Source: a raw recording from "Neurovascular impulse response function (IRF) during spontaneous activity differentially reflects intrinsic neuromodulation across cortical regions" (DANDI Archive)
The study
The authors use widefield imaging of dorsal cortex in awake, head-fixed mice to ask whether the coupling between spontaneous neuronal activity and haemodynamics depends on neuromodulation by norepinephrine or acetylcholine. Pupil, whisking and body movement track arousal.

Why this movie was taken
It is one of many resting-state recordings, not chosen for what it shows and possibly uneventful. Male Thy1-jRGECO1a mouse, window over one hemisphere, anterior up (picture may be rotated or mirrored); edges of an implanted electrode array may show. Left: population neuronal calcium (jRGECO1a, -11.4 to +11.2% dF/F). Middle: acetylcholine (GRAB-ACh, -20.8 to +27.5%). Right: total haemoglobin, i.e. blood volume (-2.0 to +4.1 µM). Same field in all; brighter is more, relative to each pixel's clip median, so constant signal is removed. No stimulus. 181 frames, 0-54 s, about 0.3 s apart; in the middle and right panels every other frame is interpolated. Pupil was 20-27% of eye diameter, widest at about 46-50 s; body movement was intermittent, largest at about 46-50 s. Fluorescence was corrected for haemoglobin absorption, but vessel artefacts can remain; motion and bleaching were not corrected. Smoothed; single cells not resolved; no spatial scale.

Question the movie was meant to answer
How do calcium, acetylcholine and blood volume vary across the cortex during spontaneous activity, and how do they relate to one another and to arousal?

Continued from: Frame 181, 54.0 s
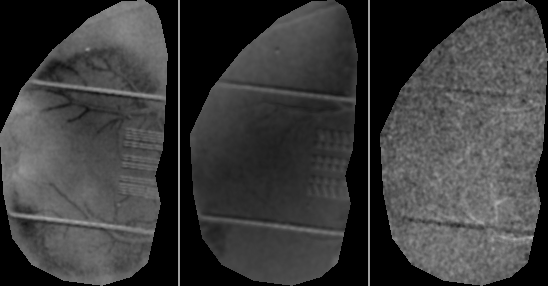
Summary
Pyramidal populations switch activity locally within fractions of a second, cholinergic tone drifts slowly and broadly, and arterioles adjust blood volume with a lag. All three follow bouts of movement and rest. GRAB-ACh was lowest near 1.2, 18.0 and 34.8 s and fell again by 54 s. It peaked at 8.4, 25.2 and 46-47 s, probably as basal forebrain release waxed and waned. Calcium formed shifting lateral, medial and posterior patches on a shared rise and fall that led the sensor by 0.6-0.9 s (field means, r about 0.85; sensor delay may explain the lead). During rest, posterior calcium dropped at 10.5-11.1, 15.6, 17.7 and 27.6 s, and frontal-lateral calcium at 12.0, 16.5, 33-35 and 52.8 s.

Blood volume rose after posterior or medial activation at 3.0, 7-8, 24.0, 30.0 and 39.6-40.2 s, and across most of the hemisphere at 48-48.6 s, during the largest movement and pupil dilation. Some surges drew little (40.8 s). Displacement makes the sharpest vessel detail unreliable, but it does not track the calcium drops.

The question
The movie answers partly. Before the large bout, blood volume followed local calcium by about 0.6 s in central and medial cortex (r about 0.8) and posterior cortex (0.65), but weakly in lateral and frontal-lateral cortex (0.2-0.4) and not in frontal-medial cortex. Once calcium was accounted for, acetylcholine added almost no prediction of blood volume, except for a negative relation frontal-medially. At 45.3 s acetylcholine was high while blood volume was near its median. In 2 s averages, calcium followed whisking (r 0.85) and movement (0.74); acetylcholine followed pupil (0.67) and movement (0.65), as cholinergic axons do in other work (PMC10238096). Acetylcholine climbed before the 46-50 s bout, stayed high through it and fell steeply from 49.8 s as it ended. This is one short clip with few independent cycles. Norepinephrine is unmeasured, and correlation cannot show that acetylcholine changes the coupling.

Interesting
1. Acetylcholine troughs were 16.8 s apart twice, then at least 19 s. This may be an infraslow rhythm, but another recording of this mouse showed a slow decline over about 35 s and one large rise with movement, so arousal bouts explain it as well. Confidence in a rhythm is low. Longer recordings with basal forebrain axon imaging would test it.

2. Frontal-lateral calcium drops cluster in rest rather than strictly at low acetylcholine. They fell more than 5% in 23% of frames with little movement and 5% of the others, and similarly (17% and 3%) in the second recording; the 12.0 s drop came with acetylcholine near its median. Quiet, synchronized silent states are plausible. The scalloped, vessel-lined edge appears in both recordings and swings both ways with calcium, so it probably marks a stable optical property of this window, not the border of silence. Confidence is moderate for the pairing, low for the cause. Local electrophysiology and a calcium-insensitive fluorophore could separate neuronal pauses from absorption.

3. Compact frontal-medial and posterior-lateral acetylcholine patches recur at each peak, about 1.3-1.7 times stronger than nearby cortex. The frontal one was not visible in the second recording despite a larger cholinergic rise, so a permanent difference in innervation or sensor expression is not enough; local release or a change in tissue or optics between sessions is possible. I am sure they recur here, but unsure of the cause. Repeated sessions with a non-binding GRAB mutant and maps of cholinergic axons would distinguish these.

